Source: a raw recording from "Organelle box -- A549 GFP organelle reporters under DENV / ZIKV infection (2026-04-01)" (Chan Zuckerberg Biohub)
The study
Live human A549 lung adenocarcinoma cells, each well carrying one GFP-tagged organelle marker (SEC61B, TOMM20, EEA1 or CLTA), were imaged in 3D every 6 h on a spinning-disk confocal, uninfected or after dengue or Zika virus was added.

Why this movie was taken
It is one of 17 dengue fields with the TOMM20 marker (wells B3, B4), collected alongside 16 Zika and 6 uninfected fields; this one is from well B4. It was not chosen for any event and may be uneventful. Left: GFP-TOMM20, marking the mitochondrial outer membrane, as a maximum projection that may not span the whole cell depth (gamma 0.7, fixed contrast; brightest parts can saturate). Right: label-free phase, one plane, reconstructed from brightfield. Scale 0.352 µm per pixel. Only 4 frames, at 0, 6, 12 and 18 h after the first; filming began a few hours after virus addition, exact delay and dose not given. No channel shows which cells are infected. Cells can move, divide or detach unseen between frames. Bleaching, drift and focus are uncorrected. Fields of one well may overlap and are not independent replicates.

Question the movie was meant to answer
In a well given dengue virus, do mitochondrial shape, distribution or signal, and the cells' number and appearance in phase, change over 18 h, and if so how and when?

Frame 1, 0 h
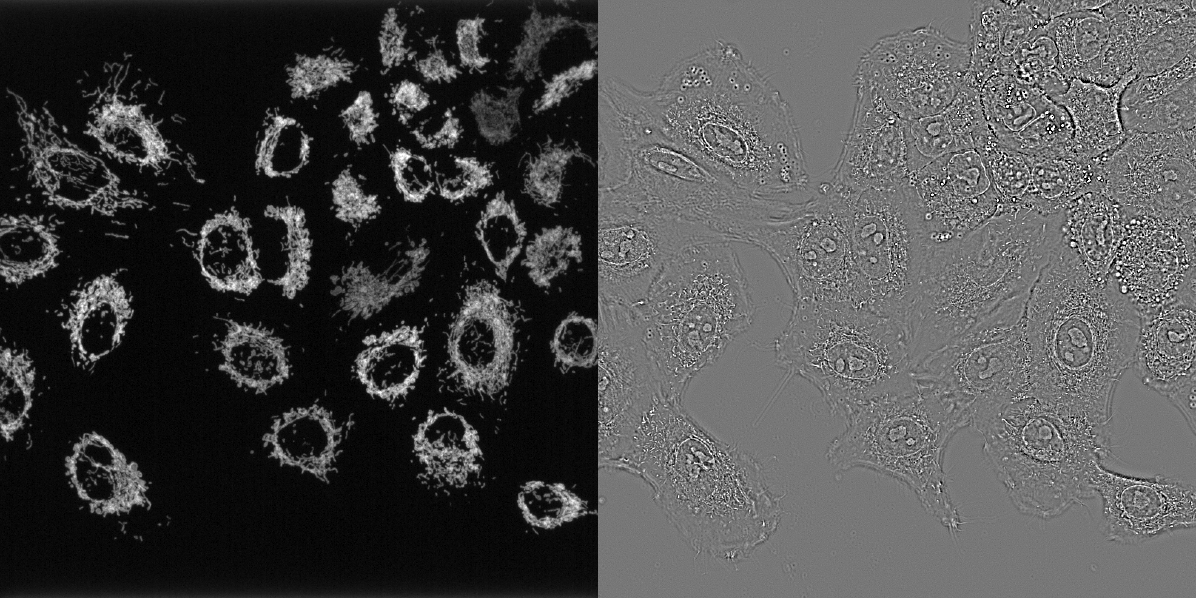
These A549 lung epithelial cells carry GFP-TOMM20, a receptor subunit of the import complex in the mitochondrial outer membrane, so the marker outlines the organelle without reporting its membrane potential or ATP output. Mitochondria normally keep their shape by balancing mitofusin-driven fusion against DRP1-driven fission, and motors spread them along microtubules. Dengue replicates on ER membranes that contact mitochondria. In other studies its proteins have both elongated mitochondria, by suppressing DRP1, and fragmented them, by cleaving mitofusins, so either outcome is plausible here.

At this first time point, already hours after virus addition, the cells look viable: they are flat and attached, with intact nuclei, clear nucleoli and broad lamellae. Most hold their mitochondria in a dense perinuclear ring or one-sided cap of short, intertwined tubules, leaving the lamellae nearly empty. A few, notably two neighbours at the sheet's left, send long filaments outward. Dimmer cells probably express less marker. In the crowded upper-right group, several cells are packed with round, refractile vesicles or droplets; crowding, metabolic state or early infection could explain these. Without an infection marker or a pre-virus frame, the perinuclear clustering cannot be attributed to dengue, so this frame serves as the reference, not a true uninfected baseline.

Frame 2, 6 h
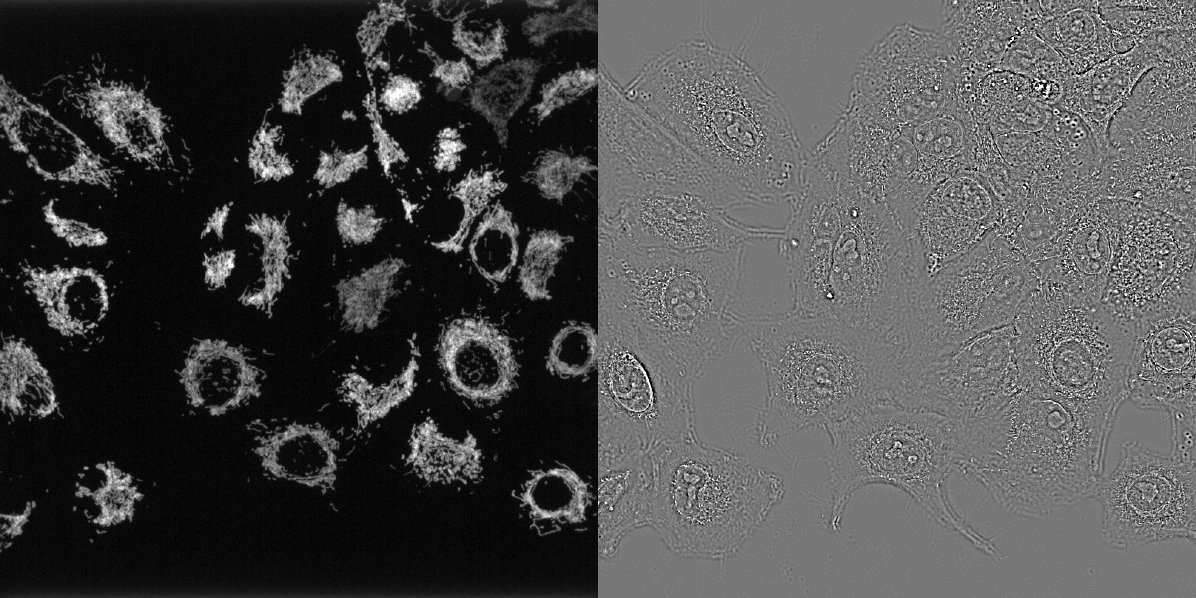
Over these six hours the cells mainly migrate and rearrange, with no clear sign of virus-induced damage. They stay flat and attached in unchanged numbers (33 and 34 mitochondrial clusters), with intact nuclei, and spread into some of the bare space; the cell at the sheet's lower edge now trails two long tails, as a crawling A549 cell does when its rear detaches slowly.

The mitochondria move with their cells. Several perinuclear rings have opened into one-sided caps. Two cells that were already neighbours near the sheet's centre have pressed their nuclei closer together, and the ring of one has apparently broken into two compact patches while the other keeps its long cap. Nuclear movement and microtubule-based transport probably cause this, although dengue-driven redistribution remains possible. Within most clusters the mitochondria are still short to medium tubules, so neither widespread fragmentation nor hyperfusion is evident. TOMM20 signal also shows no consistent shift, with dim cells remaining dim.

Many cells in the crowded group show fewer refractile vesicles, and the group looks flatter. They may have cleared or consumed the vesicles, or spread thinner. Phase texture also softens across the rest of the field, though less, so a different focal plane explains part of the loss; the earlier vesicles do not yet support progressive infection damage.

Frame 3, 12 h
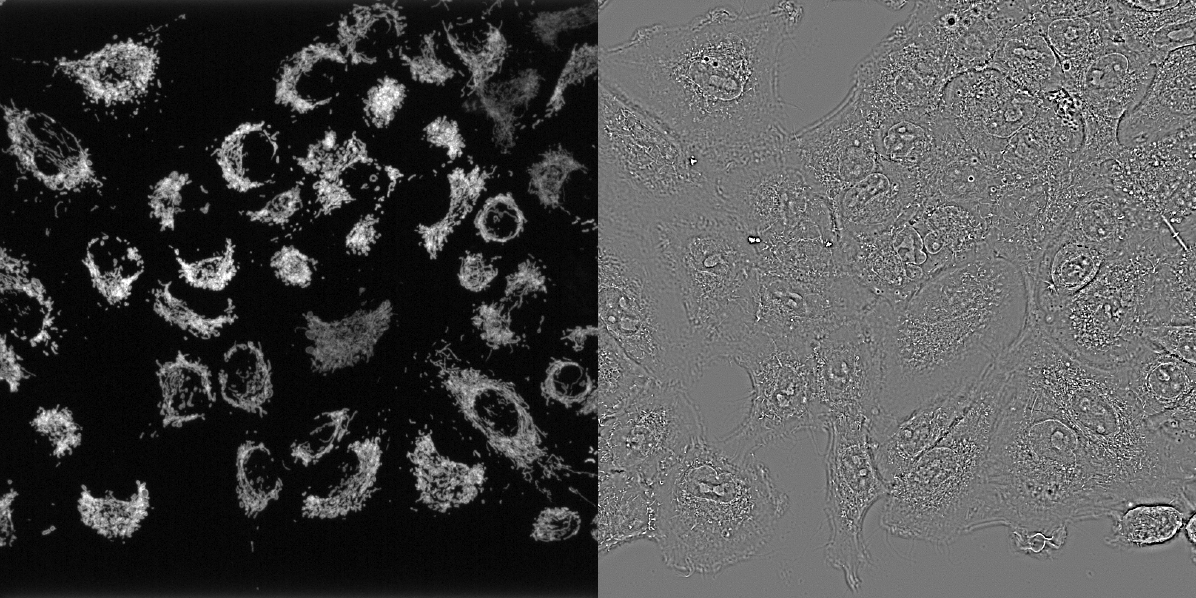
The population is probably proliferating. Mitochondrial clusters rise from 34 to about 42 while the cells spread into more of the bare space, and several sit as small neighbouring pairs, each with its own ring or crescent, as daughters would after inheriting part of the network. Most tellingly, two smaller ringed cells now lie side by side beside the lower-left gap, where a single larger ringed cell lay at 6 h. No mitosis was caught, so migration into the field could also contribute. At the lower right edge, a compact, refractile cell meets another at a narrow neck; this could be late division, and similar joined pairs occur in an uninfected field of this experiment, though rounding before detachment looks similar. The small refractile body nearby carries no clear TOMM20 signal and may be a cell remnant or a ruffled edge.

Mitochondrial shape changes in individual cells rather than across the sheet. One of the two filament-bearing neighbours at the sheet's left has lost most of its long peripheral filaments, leaving a compact mass of short tubules and beads around its nucleus as it moves away over a broad lamella; its neighbour stays tubular. Some central cells also hold short, rounded mitochondria with a few small rings, while a spread, elongated cell at lower right has long filaments. Retraction toward the nucleus, local fission, stress or recent mitosis, when CDK1 activates DRP1, could each shorten the network in one cell. Over the whole field the share of short pieces barely changes, so a general shift toward fission is not supported. TOMM20 brightness shows no clear overall change.

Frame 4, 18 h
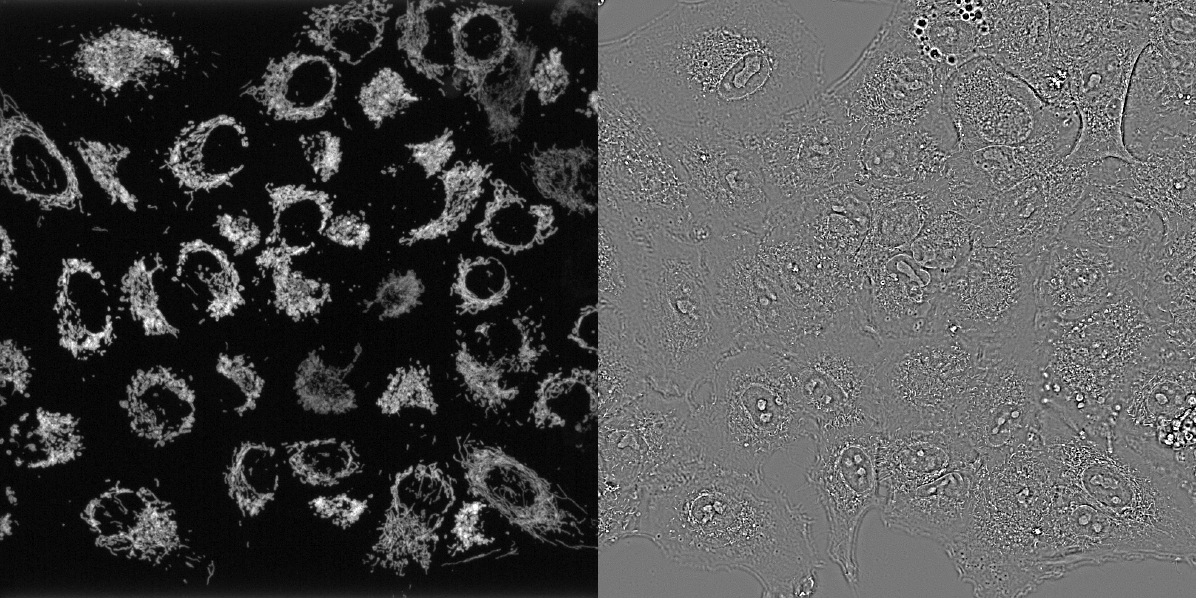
The sheet keeps spreading and probably growing, to about 45 mitochondrial clusters, with a further likely division. The large, weakly TOMM20-expressing cell near the centre has been replaced by two smaller, similarly dim cells about 40 µm apart. Mitosis was not caught, but sharing low expression fits daughters that split one mitochondrial population. Cells have also closed much of the bare gap at lower left. The compact refractile cell at lower right is gone; it may have re-spread or detached.

Mitochondrial architecture still differs from cell to cell. Some central cells hold short, beaded mitochondria, while others show open perinuclear rings of distinct tubules. Of the two left-hand neighbours, one keeps a long tubular ring, but the other, now spread over a very broad lamella, has gathered its short mitochondria into a cap on one side of the nucleus. The elongated cell at lower right keeps long filaments. Fission, fusion and transport therefore probably remain balanced differently in each cell, with no clear shift in TOMM20 brightness or in the field-wide share of short pieces.

In one cell at the top edge, the few large vesicles seen at 12 h have multiplied into an arc of dense, refractile bodies 1.5–2 µm across around the nucleus. TOMM20 signal is reduced inside them and forms no bright rim, so they are probably lipid droplets or vacuoles rather than swollen mitochondria. A second refractile cluster, at the right edge, may be vacuoles or debris. Meanwhile the crowded group has lost still more of its vesicle texture. With no widespread rounding or loss, this field shows no clear dengue cytopathic effect by 18 h, though subtle or unmarked infection remains possible.

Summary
A549 cells balance mitochondrial fusion and fission while motors move mitochondria along microtubules. GFP-TOMM20 outlines the outer membrane but does not report mitochondrial function. At 0 h, most cells held short, intertwined tubules in perinuclear rings or caps, while a few spread cells sent filaments outward. By 6 h the cells had migrated without a rise in number, and several rings had opened into one-sided caps. By 12 h there were clearly more clusters, many in neighbouring pairs, including two small ringed cells where one larger one had been; one filament-bearing cell had lost its peripheral filaments, and some central cells held short, beaded mitochondria. By 18 h the sheet had filled most of its lower-left gap, two weakly expressing cells lay where one had been, probably daughters, and one cell had filled with large vesicles. Overall, the sheet behaved like a viable, migrating and probably proliferating population, in which each cell set its own mitochondrial shape and placement.

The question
The movie answers this partly. Mitochondrial distribution changes cell by cell, with rings opening into caps between 0 and 6 h. Short or beaded forms are conspicuous in individual cells from 12 h, but the field-wide share of short pieces stays near 41–45%, much as in an uninfected field of the same experiment (41–46%), so no overall shift toward fission is shown. TOMM20 brightness within mitochondria stays level; total signal rises only because mitochondria cover more of the field. Mitochondrial clusters number about 33, 34, 42 and 45 at 0, 6, 12 and 18 h, so most of the rise falls between 6 and 12 h, although migration and split clusters make this approximate. In phase, bare space falls from roughly 30% to 10%, within the range of two uninfected fields (to about 12% and 5%). Most cells stay flat and attached, and one compact cell at 12 h is absent at 18 h. No widespread cytopathic effect appears. Without an infection marker, and with so few control fields, no change can be attributed to dengue.

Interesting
1. Neighbouring cells keep different mitochondrial architectures, and two that began alike diverged: of a filamentous pair, one stayed tubular while the other lost its long filaments by 12 h. The difference is clear, the cause unknown: infection, cell-cycle stage or spreading could explain it. Viral NS3 or dsRNA staining with a cell-cycle reporter, compared with uninfected fields, would separate these.

2. Low TOMM20 expression seems to be inherited: one dim cell at 12 h gives way to two similarly dim cells, about 40 µm apart, at 18 h. I am moderately confident, since a second dim cell could have moved in. If true, stable transgene silencing or low copy number may mark lineages. Imaging every 10 minutes with a nuclear marker would test this.

3. Refractile vesicles fill the crowded group at 0 h and thin out there through 18 h, while from 12 h one cell at another site accumulates vesicles 1.5–2 µm across without a TOMM20 rim. Two other dengue fields also hold coarse vesicle clusters at 12–18 h, whereas two uninfected fields show little of this at 18 h, though one had such a cluster at its start. The early vesicles might be lipid droplets being consumed, which dengue promotes through lipophagy in other studies [PMC3185800]; the late ones could be droplets, vacuoles or dying-cell remnants. Confidence is low because phase shows one plane and few fields were compared. BODIPY and LysoTracker z-stacks, with and without virus, would identify them.

